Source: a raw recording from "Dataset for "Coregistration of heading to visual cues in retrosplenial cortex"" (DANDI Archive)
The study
The authors image calcium activity in posterior dysgranular retrosplenial cortex of awake, head-fixed mice inside a round, air-floated chamber with visual cues on its wall, to ask how this cortex relates the sense of heading to visual landmarks. Other recordings vary the cues, what drives the rotation, or the imaged cells or axons.

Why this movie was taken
It is one of many recordings, here with the second of two wall-cue sets that were swapped between recordings. Female mouse SKKS090 (TITL-GCaMP6s, Slc17a7-Cre) expresses GCaMP6s in excitatory neurons; brightening reports calcium rises from firing. One two-photon fluorescence panel, excitation 920 nm, 1.36 µm per pixel (about 650 µm across). A motor turns wall and floor around the mouse throughout, in the first rotation block, lit according to the protocol. Heading starts at 266 degrees and changes by about 20 degrees per second; full turns end at 17.9, 35.8 and 53.8 s. Cue positions were not recorded. The 150 frames cover 0 to 59.6 s, 0.4 s apart, each averaging four raw frames; timing assumes 10 raw frames/s, though the file states about 20. The excerpt is a central crop, slightly smoothed, with fixed contrast and sideways motion corrected; focus shifts remain. Orientation may be rotated or mirrored.

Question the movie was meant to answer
Does the activity of individual neurons vary with heading relative to the wall cues, and is any such relation repeated across turns?

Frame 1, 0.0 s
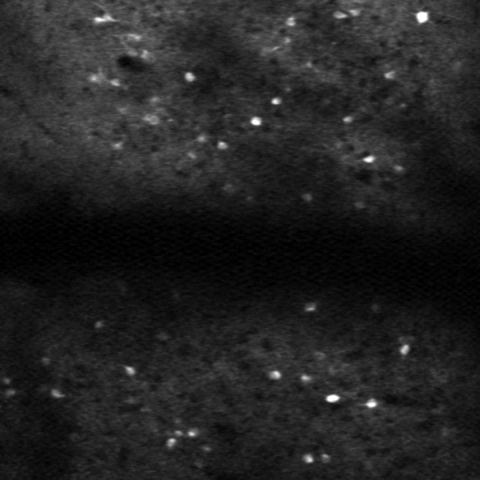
Excitatory neurons of the dysgranular retrosplenial cortex fill this plane, within a dense neuropil of dendrites and axons. This cortex receives visual input and, via the anterior thalamus, head-direction signals; from other work, it is thought to help anchor the sense of heading to landmarks. When a neuron fires, calcium enters through voltage-gated channels and binds GCaMP6s, whose fluorescence rises within a few hundred milliseconds and fades over a second or more, so at 20 degrees per second each response trails across tens of degrees. Because the mouse is head-fixed while wall and floor turn, heading here is defined relative to the cues, without vestibular rotation. A heading-related neuron should brighten at a similar point in each turn.

At 266 degrees, a sparse, scattered set of somata is bright, on both sides of a dark band, while many others are dim or show only as dark spots in the neuropil. The band is probably a large surface vessel, perhaps the midline sinus, whose blood absorbs light, and the small dark oval is probably a smaller vessel. Bright cells may be firing, or may simply hold more indicator or resting calcium; one frame cannot separate these, nor show tuning.

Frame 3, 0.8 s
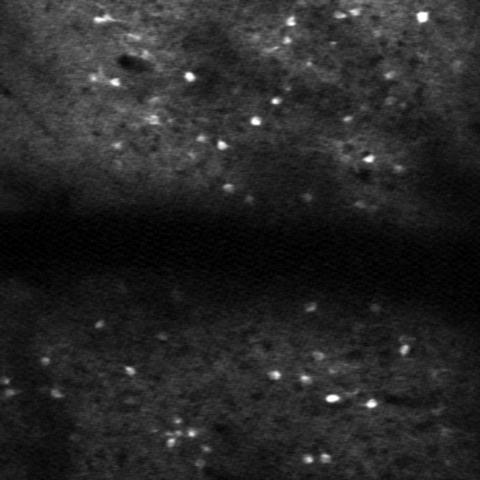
A small, scattered subset of excitatory neurons probably gained calcium over these roughly 16 degrees of turn, while most of the population changed little. The clearest rises come mainly after 0.4 s, in a soma beside the small vessel, another farther toward the dark band, and one at the band's edge; across the band, one of a close pair also brightens. A rise within 0.4 s fits the onset of a GCaMP6s response to a short burst of spikes. Nearby somata stay steady, and one to the side of the vessel cell fades back after a brief rise, so the change is not shared by every cell.

Some of it may still be tissue moving in depth: the vessel's dark profile lengthens, and several faint somata and a thin process appear together by 0.8 s, which would also happen if the plane shifted slightly. Whether these neurons prefer this heading can only be judged when it returns, near 18 s.

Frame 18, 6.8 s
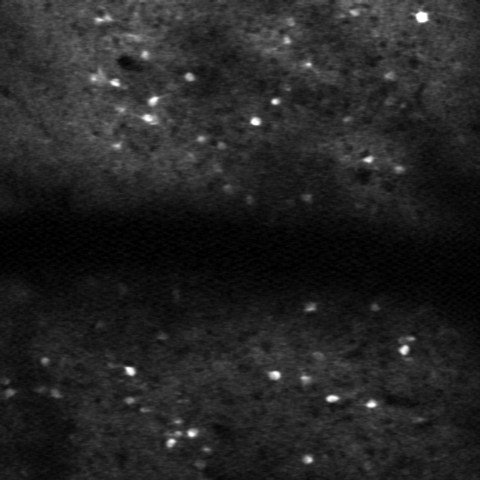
Over about 120 degrees of turn, activity passed from some excitatory neurons to others instead of rising everywhere. Some of the early fading was probably optical: by 2.8 s the neuropil pattern, which had shifted near 0.8 to 2.0 s, was back where it began, just as the soma farther toward the dark band faded. Other losses were slower and separate: one of the close pair across the band sank gradually until about 5 s, and the one near the small vessel dimmed only after 4.8 s. Meanwhile, a soma between vessel and band rose by 2.8 s, one far from the band on the vessel's side switched on between 3.2 and 3.6 s and faded over about 2 s, and another climbed from 4.4 to 6.0 s, with a thin process, probably its dendrite, lighting up alongside.

Steady neighbours and a less mobile neuropil pattern after 2.8 s make firing the better reading of these later rises. The rise lasting from 2.8 to 6.8 s probably needed continued spiking, since GCaMP6s from a brief burst should largely decay by then. Staggered responses would fit different preferred headings, but unrelated spontaneous activity could look the same in a single pass.

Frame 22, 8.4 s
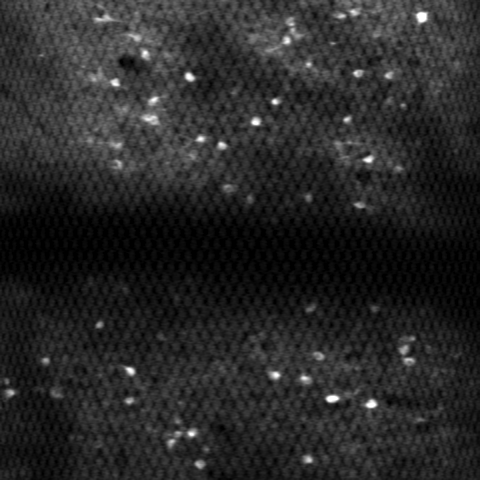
The tissue probably moved slightly in depth at the end of this roughly 32-degree stretch, so most of the sudden change cannot be read as a wave of firing. Between 8.0 and 8.4 s, somata on both sides of the dark band appeared or sharpened together, thin processes came into view, and several cells took on ring-like outlines. Over the same step, others dimmed, including one in the cluster far across the band. Fresh outlines and simultaneous gains and losses suggest a different slice through cell bodies and dendrites, perhaps because the mouse moved.

Some firing may be mixed in. A soma at the band's edge emerged gradually from about 7.2 s, before the abrupt step, as a calcium rise could. Two neighbours farther from the band brightened strongly by 8.4 s while the bright pair beside them stayed nearly steady, but unequal depth could also explain that. Movement or arousal could itself recruit retrosplenial neurons, so these changes say little about heading.

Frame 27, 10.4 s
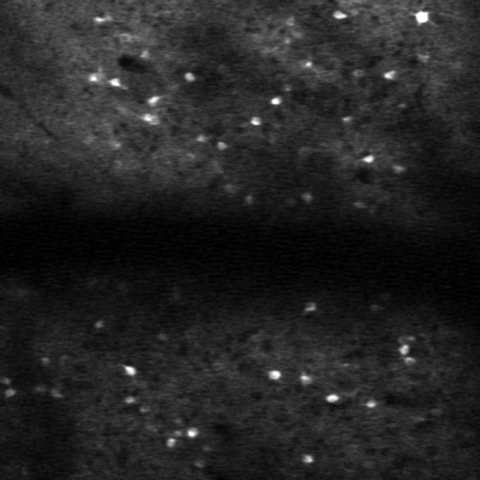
Many of the excitatory neurons that appeared together at 8.4 s lost signal over the next 2 s, about 40 degrees of turn, probably from two overlapping causes. The imaging plane moved back: the neuropil pattern had largely reverted by 9.2 s, and somata that had dimmed at the 8.4 s step, including two across the band, recovered by about 10.4 s. The ring-like soma near the band and a fainter one across it faded along with this return. Other cells decayed more slowly than the plane moved: two neighbours between vessel and band, and one far from the band on the vessel's side, sank steadily to 10.4 s. This fits calcium clearing and GCaMP6s unbinding, so some of the 8.4 s change was probably firing, perhaps with arousal or movement. Across the band, one of two adjacent bright somata dropped well below its partner.

Against this decline, a soma on one flank of the small vessel, about 60 µm from it, strengthened steadily from about 9.2 s, and two far from the band, on the other side of the field, brightened by 9.6 s. Their selective rise suggests new spiking, though the flank cell may owe part of its gain to the returning plane; if heading drives these rises, they should recur near 27 to 28 s.

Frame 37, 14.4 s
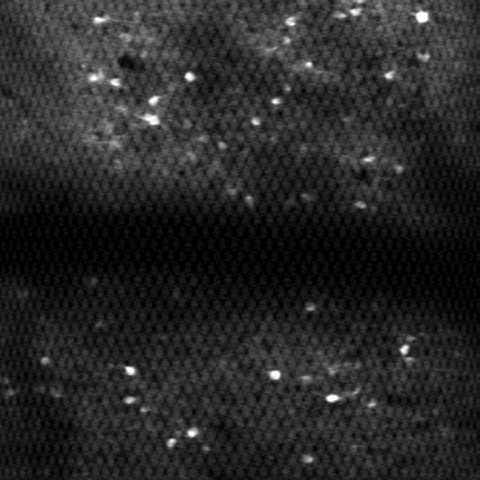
Excitatory neurons again changed largely one by one over these 80 degrees or so of turn, while the neuropil pattern stayed nearly constant. Between vessel and band, one member of a touching pair rose abruptly between 10.4 and 10.8 s, matched its partner by about 13 s and stayed bright, probably through repeated spiking. Beside the pair, a fainter soma rose around 11.6 to 12.4 s and faded by 14.4 s, as GCaMP6s would after a short burst. Between 12.0 and 12.4 s several somata far from the band switched on together, one from near darkness, beside a neighbour that dimmed.

The flank soma that had strengthened from 9.2 s peaked by 10.8 s, dipped at 12.8 s and recovered by 13.6 s. A different soma, on the opposite side of the vessel and about 80 µm from it, brightened by 10.8 s and was high again from 12.4 s.

These gains while neighbours fade fit selective firing, and heading tuning would predict their return near 29 to 30 s. At 14.4 s a lattice-like texture crosses even the dark band, so it is recording noise, not neuropil activity; it also disturbs the vessel's outline and the faint processes, so a depth shift cannot be read from that frame.

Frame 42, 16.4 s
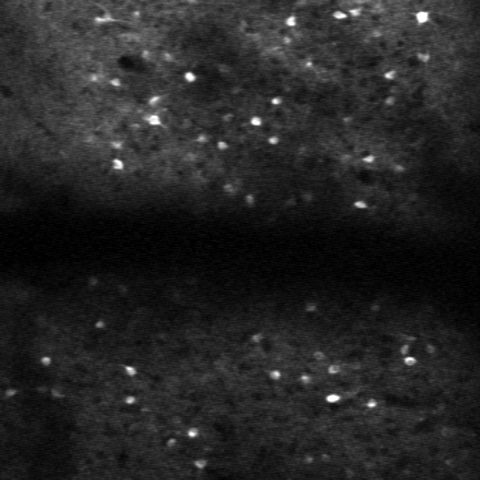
The imaging plane shifted between about 14.4 and 15.2 s, and several excitatory neurons also gained calcium over these 40 degrees or so of turn. The neuropil took on the pattern it had at 8.4 s, somata across the band became rings, as happens when the plane cuts through cell bodies whose nuclei exclude GCaMP6s, and two somata beside the small vessel dimmed. In one tight cluster across the band a soma faded to a ring while its neighbour brightened, as at 8.4 s, so that apparent handover is probably depth. A crescent-shaped soma near the dark band emerged at the same moment, but it became much brighter than at 8.4 s and stayed so, which suggests firing as well.

Other rises are more convincing. A soma between vessel and band began brightening by 14.8 s, before most of the shift, and was near its peak at 15.6 s. After 15.2 s, with outlines nearly stable, a soma at the band's edge rose by 16.0 s, as did two faint ones across the band. The soma on the vessel's opposite side stayed bright, now for over 5 s and 100 degrees, so it is either broadly tuned or not driven by heading. Heading tuning would bring the late risers back near 34 s.

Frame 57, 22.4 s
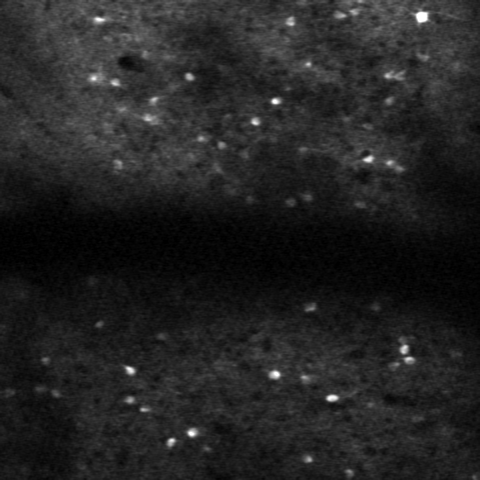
As the second turn began, near 17.9 s, some excitatory neurons stopped firing or fired less while a few others took over, with a slow depth drift mixed in after about 20 s. Between vessel and band, one soma brightened by 18.4 s, held to 20.4 s and faded by 22.4 s while its neighbour changed less, which fits spiking followed by calcium clearance. It is the soma that brightened at 0.8 s, at a heading within about 20 degrees, so this is a first hint of repetition; but the plane was similarly placed both times, and it had also brightened at 8.4 s, far from this heading.

Several earlier responders ran down. The soma on the vessel's opposite side dimmed after 19.2 s, ending about 9 s of elevated signal, roughly 180 degrees and broad for sharp heading tuning. The late-rising member of the touching pair, the crescent-shaped soma and one at the band's edge also declined over several seconds, slowly enough to be calcium clearance.

Across the band, one of the close pair seen early in the first turn peaked at 19.6 s. It is not the member that fired then, which stayed dark, so this is not that cell's return. Faint somata emerging near the band's edge after 20 s, as others faded, could come from the drifting plane.

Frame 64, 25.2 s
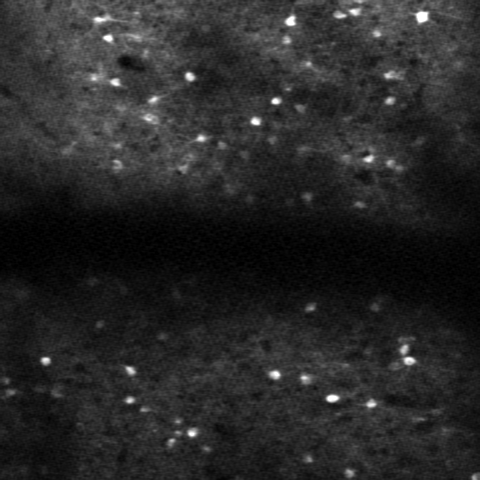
Excitatory neurons changed in two ways over these 56 degrees or so of turn: a mixed shift affecting many cells between about 22.8 and 24.0 s, then a cleaner, single-cell response at the end. In the first phase, a soma beside the small vessel, dark at 22.4 s, was strongly bright by 23.2 s and stayed so, far more than the modest movement of the plane would explain. It had brightened faintly near 4.8 to 5.2 s, at almost the same heading. A soma far from the band on the vessel's side also rose by 23.2 s and had been moderately bright near 5.2 s, so both are candidates for heading tuning. One far across the band brightened by 24.0 s. Other outlines and thin processes emerged nearby and a soma at the band's edge vanished, so the plane probably moved in depth too.

The last event is better evidence of firing. Across the band, a soma switched on between 24.8 and 25.2 s together with fine processes, probably its dendrites, while its bright neighbours held steady; a spike burst would load both with calcium. Between vessel and band, a soma with processes brightened by 23.2 s. It lies about 80 µm from the soma that rose with its process from 4.4 s, so it is a different cell. It was itself bright near 4.0 s, at a heading within about 30 degrees, but also at 8.4 and 18 s, which argues against a sharp preference.

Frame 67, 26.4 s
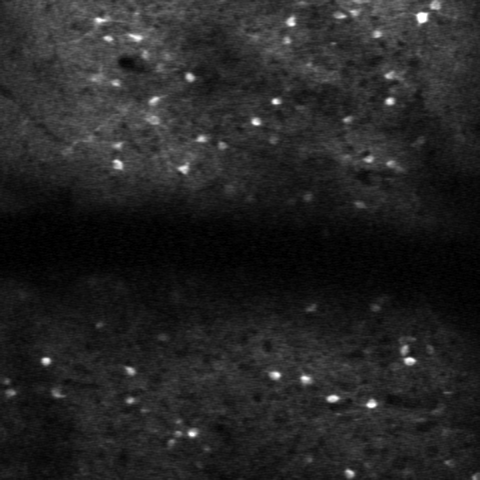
Two excitatory neurons at the edge of the dark band on the small vessel's side probably fired in turn over these 24 degrees. A crescent-shaped soma brightened between 25.2 and 25.6 s and stayed bright, then a triangular one, already faint, rose sharply by 26.0 s and held, while most compact bright somata farther along changed less. The crescent soma is the one that appeared at 8.4 s, within about 15 degrees of this heading, so its return is compatible with tuning; but it was also bright from about 15 to 20 s, through very different headings. The triangular soma showed no signal at 8.4 s, so its firing now is not a repeat.

The imaging plane also moved. By 26.0 s the neuropil had taken on the pattern it showed at 8.4 and 15.2 s, so part of the crescent soma's return is probably depth. On the vessel's far side, one soma brightened as its neighbour dimmed; two between vessel and band faded, and an oblique process came into view. Across the band, the soma that switched on by 25.2 s stayed bright while its processes faded. Thin dendrites can clear calcium faster than somata, but they may simply have left the plane.

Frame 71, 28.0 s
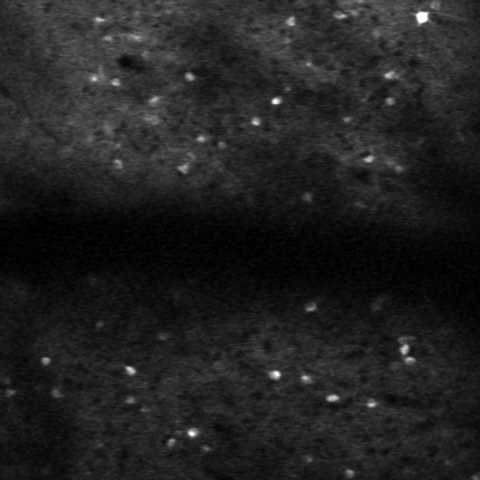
Many excitatory neurons gradually lost calcium over these 32 degrees or so of turn, while a few rose. At the band's edge, the crescent-shaped and triangular somata faded step by step but largely kept their shapes, as did several compact somata on both sides of the band. The imaging plane moved part of the way back by 26.8 s, when the oblique process left view, then changed little until 27.6 s. The somata kept fading through that steadier second, which fits calcium clearing and GCaMP6s unbinding as spiking slows.

In the tight cluster across the band, one soma brightened by 28.4 s as its touching neighbour dimmed. The same exchange accompanied the plane's movements at 8.4 and 15.2 s, so it is probably depth here too. The flank soma beside the small vessel ended a little brighter, well below its level near 10 s; this is only weak support for the return predicted from about 9.2 s.

A shared decline occurred at these headings in the first turn, but the plane was also returning then. Because the same plane shift came and went near 1.2 and 15 to 20 s, at other headings, the repeat is weak evidence for heading-linked activity.

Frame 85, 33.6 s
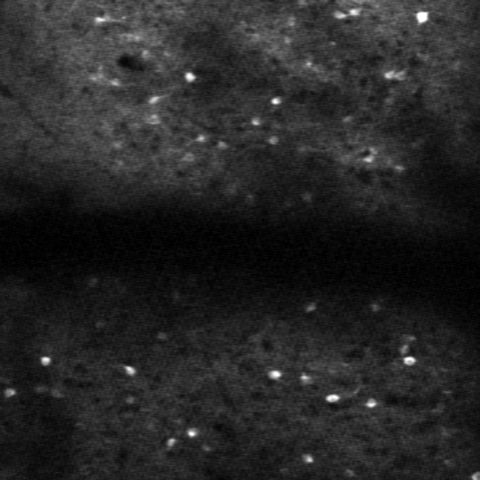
Excitatory neurons mostly kept losing calcium until about 31.6 s, then several brightened at the end of these 112 degrees or so of turn. The triangular soma at the band's edge faded by about 31 s and did not return, consistent with ended spiking. A soma between vessel and band dimmed, then partly recovered by 33.6 s. The touching pair predicted for 29 to 30 s stayed dim, which weakens that case for tuning. One soma far from the band that had switched on at 12.4 s rose again between 32.0 and 32.8 s, about 40 degrees later in heading.

Between 32.8 and 33.6 s, a compact soma near the small vessel brightened, two far across the band strengthened, and one closer to the band on the vessel's side appeared from near darkness. This last cell is the one that began to rise at 14.8 s, so it returned within about 20 degrees of its first heading. The crescent-shaped and band-edge somata that rose with it then did not. The plane was starting to shift again at 33.6 s, so depth is mixed into these changes.

Across the band, the tight cluster's two somata swapped brightness, the brighter one now ring-like. The swap began by 32.8 s, slightly before the plane moved, so firing may contribute.

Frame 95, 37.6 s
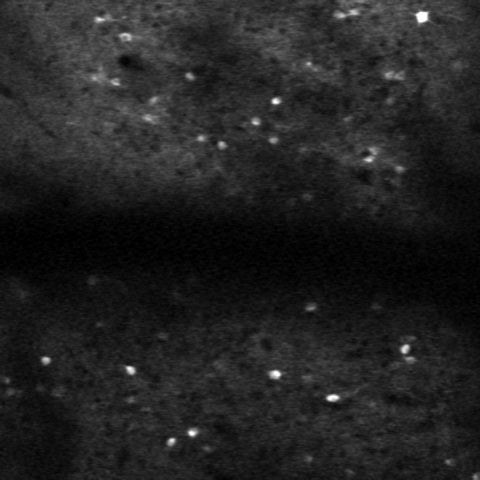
Excitatory neurons between the small vessel and the dark band fired in a staggered sequence over these 80 degrees or so of turn, as others went quiet. The soma that had brightened near the vessel by 33.6 s dimmed within 0.8 s and stayed dim. One soma peaked by 34.0 s and its neighbour near 34.8 s, and both then declined over about 2 s, as GCaMP6s would after short bursts. A third nearby strengthened slightly around 36.4 to 36.8 s. The plane shifted near 34 s and returned by about 36 s, but the two bright cells decayed more slowly than it moved, so depth alone explains them poorly.

The later-peaking soma is the one that rose near 15 s, so its predicted return near 34 s did occur, within about 30 degrees. This modestly favours heading tuning, although the plane was in the same position both times.

As the third turn began, a ring-like soma beside the vessel emerged by 36.4 s and persisted. Across the band, several somata faded, and the tight cluster's upper soma brightened as its partner dimmed. That exchange followed the plane's return, as in earlier shifts, so it is probably depth.

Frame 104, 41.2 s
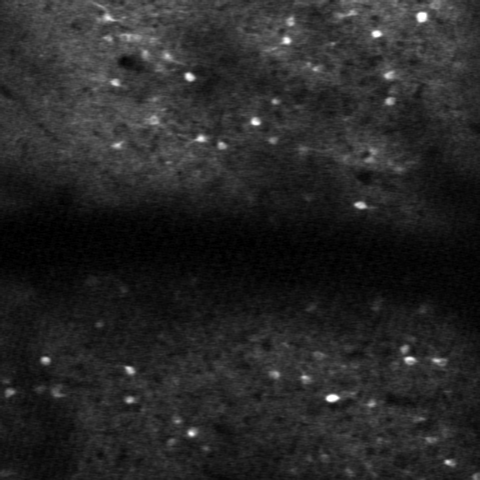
Excitatory neurons changed little until about 39.2 s; then the imaging plane began to move and many cells changed in both directions over the last 40 degrees or so of this turn. Some gains look like firing. The soma near the vessel rose by 40.0 s, before the neuropil pattern shifted, and another between vessel and band, dim until 40.8 s, rose sharply by 41.2 s. Two somata far from the band rose from near darkness between about 40.0 and 41.2 s. Over the same second, several steadily bright somata on both sides dimmed together and one at the band's edge emerged, which fits the plane leaving some cell bodies and entering others.

The soma with fine processes, probably dendrites, brightened again by 40.8 s. It is the cell that brightened near 23.2 s, at almost the same heading, and it was also bright near 4.0 s. It also brightened at 38.4 s and faded by 40.0 s, which argues against a single sharp preference. One of the two far somata likewise rose near 5.2 and 23.2 s, within about 30 degrees, and the soma beside the vessel that switched on at 23.2 s is now faintly visible.

These returns are compatible with heading tuning, but the plane was moving at 23.2 s as well as now, so depth may exaggerate them. Across the band, the tight cluster swapped brightness again, as expected from the shift.

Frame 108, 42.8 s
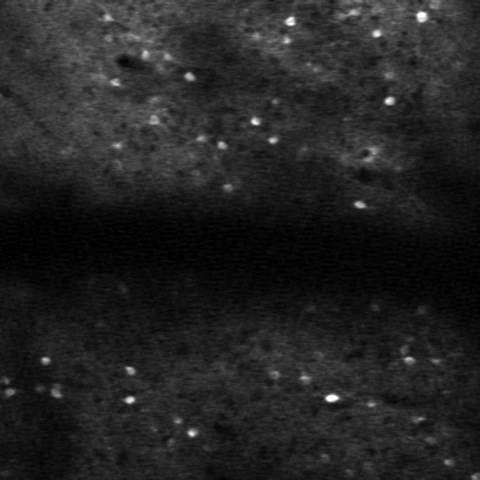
The imaging plane made its largest excursion so far over these 32 degrees or so of turn, so most brightness changes cannot be read as firing. Near 42.0 to 42.4 s even the brightest soma, far from the band, lost about a fifth of its signal and looked smaller, and several steadily bright somata on both sides almost disappeared. At the same time faint outlines came into view and a soma at the far corner emerged. These opposite changes came with the same neuropil pattern seen near 8.4, 15.2, 26 and 34 s, only stronger, and by 42.8 s it had partly reversed.

Some calcium changes are probably superimposed. A soma about halfway between vessel and band rose steadily to 42.4 s. The soma near the vessel dimmed from 41.2 s, and the one with dendrite-like processes faded with them by 42.8 s, as calcium clearance or the moving plane would produce.

At the band's edge, a soma faint at 41.6 s was clear by 42.0 s and peaked near 42.4 s. It is neither the crescent nor the triangular cell, but the one that brightened near 0.8, 4.0, 8.8 and 15.6 s. Three of those four times the plane was in this same position, and the headings differ widely, so depth explains it better than tuning.

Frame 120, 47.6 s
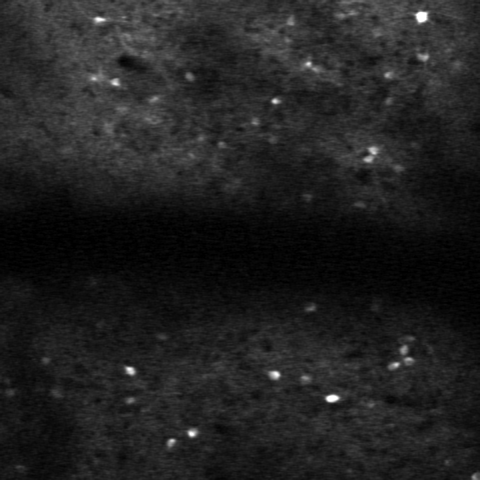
The imaging plane returned between about 43.6 and 45.2 s, and this accounts for much of the apparent handover between excitatory neurons over these 96 degrees or so of turn. Somata that had dimmed near 42 s reappeared on both sides of the band, including one between the vessel and the band's far end that brightened by 44.4 s, while cells that had appeared with the excursion faded.

Firing is clearest where the timing differs. Two touching somata beside a dark profile rose in order, by 43.6 s, before the plane had returned, and by 44.4 s, and stayed bright for 3 s or more, probably through continued spiking. Across the band, a third member of the tight cluster, faint before, rose strongly between 44.8 and 45.6 s and remained bright, while the brightest soma there held steady.

Other somata faded over 2 to 4 s, slowly enough to include calcium clearance. Similar shared declines followed 8.4 and 26.4 s, but the plane was returning each time, and it made the same excursion at other headings near 1.2, 15 and 34 s, so they do not establish a once-per-turn rhythm. The flank soma beside the small vessel emerged by 45.2 s, near the heading of its 9.2 s rise; its brightness follows the plane in part, so this recurrence is weak.

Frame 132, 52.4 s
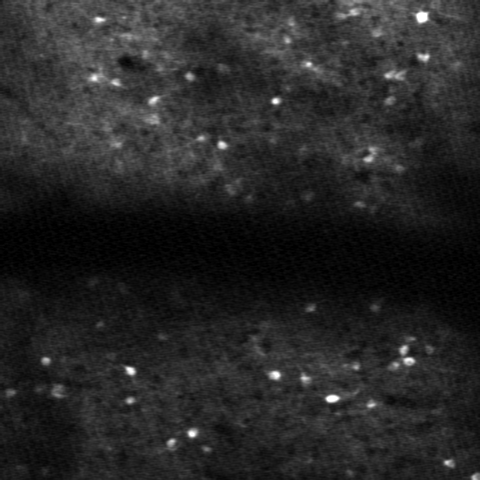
Several excitatory neurons resumed firing after the decline, over these 96 degrees or so of turn. Halfway between the small vessel and the dark band, a soma faint at 48.4 s rose sharply by 49.2 s and stayed bright, outlasting a brief GCaMP6s response, so spiking probably continued. Nearer the vessel, another brightened from 48.4 s and was strong by 51.6 s, when a thin process, probably its dendrite, also stood out.

Across the band, a soma far to the side brightened by 49.2 s and stayed elevated, while another, far from the band, strengthened by 52.4 s. The plane shifted briefly near 49.2 to 50.0 s, when a ring-like soma at the band's edge peaked as compact somata across it dimmed; both then largely reversed. The sharp risers stayed bright after this reversal, so they are better explained by firing.

Heading does not predict them well. The sharp riser is the soma that brightened at 0.8 and 18.4 s, roughly 90 to 100 degrees away in heading. The soma that rose near 15 and 34 s stayed faint at the matching heading, around 51 to 52 s, so its earlier repeat failed in the third turn.

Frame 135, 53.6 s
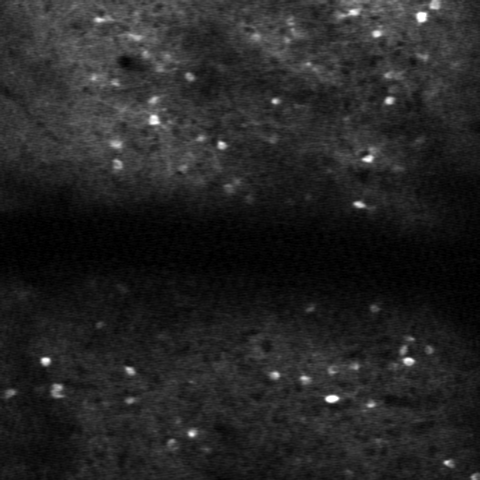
One excitatory neuron between the small vessel and the dark band probably fired a strong burst early in these 24 degrees or so of turn. Its soma was faint at 52.4 s, very bright by 52.8 s with several fine processes radiating from it, and still bright as these processes dimmed by 53.6 s. The abrupt rise suggests that spikes loaded soma and dendrites with calcium, which then cleared faster from the thin dendrites.

The plane was shifting over the same second. Two somata nearer the band strengthened stepwise, the lower becoming ring-like, as did one at the band's edge and one far across it. Two flanking the vessel dimmed, as such cells did at the 15.2 s shift. These slower, opposite changes are probably largely depth, but the burst is too steep and strong to be only that.

The bursting cell is the member of the touching pair that rose at 10.8 s, more than 110 degrees from this heading. It was still bright at the matching heading in the first turn, near 17.0 s, but only modestly so near 34.9 s, so it gives little support for a sharp preference. The band-edge soma had also peaked near 17.6 s, at this heading, but was dark near 35.6 s.

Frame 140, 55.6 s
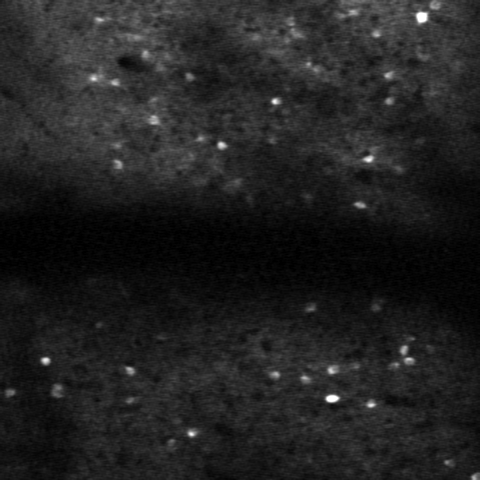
As the fourth turn began, near 53.8 s, the excitatory neuron that probably burst by 52.8 s lost calcium over these 40 degrees or so of turn: its remaining fine processes faded by 54.8 s while its soma dimmed more slowly. A soma just above the band faded too, while its lower partner held until about 55.2 s.

Across the band, two somata strengthened by 54.8 s around the steady, brightest one and then eased, probably through new firing. One of them had also been bright near 15 to 16 s but stayed dark through the large plane excursion at 42 s, so depth alone does not produce its signal. To the side of the small vessel, a flank soma brightened by 54.4 s and then eased, but it only regained the level it had at 52.0 s, before the plane shifted. Its return as the plane briefly moved back is therefore weak evidence of firing.

In the tight cluster across the band, the upper soma gained as its partner dimmed, as near the start of the third turn. These two somata have exchanged brightness with the plane at many headings, and the upper one peaked at 54.4 s, when the plane was briefly back, so this repeat does not support heading tuning.

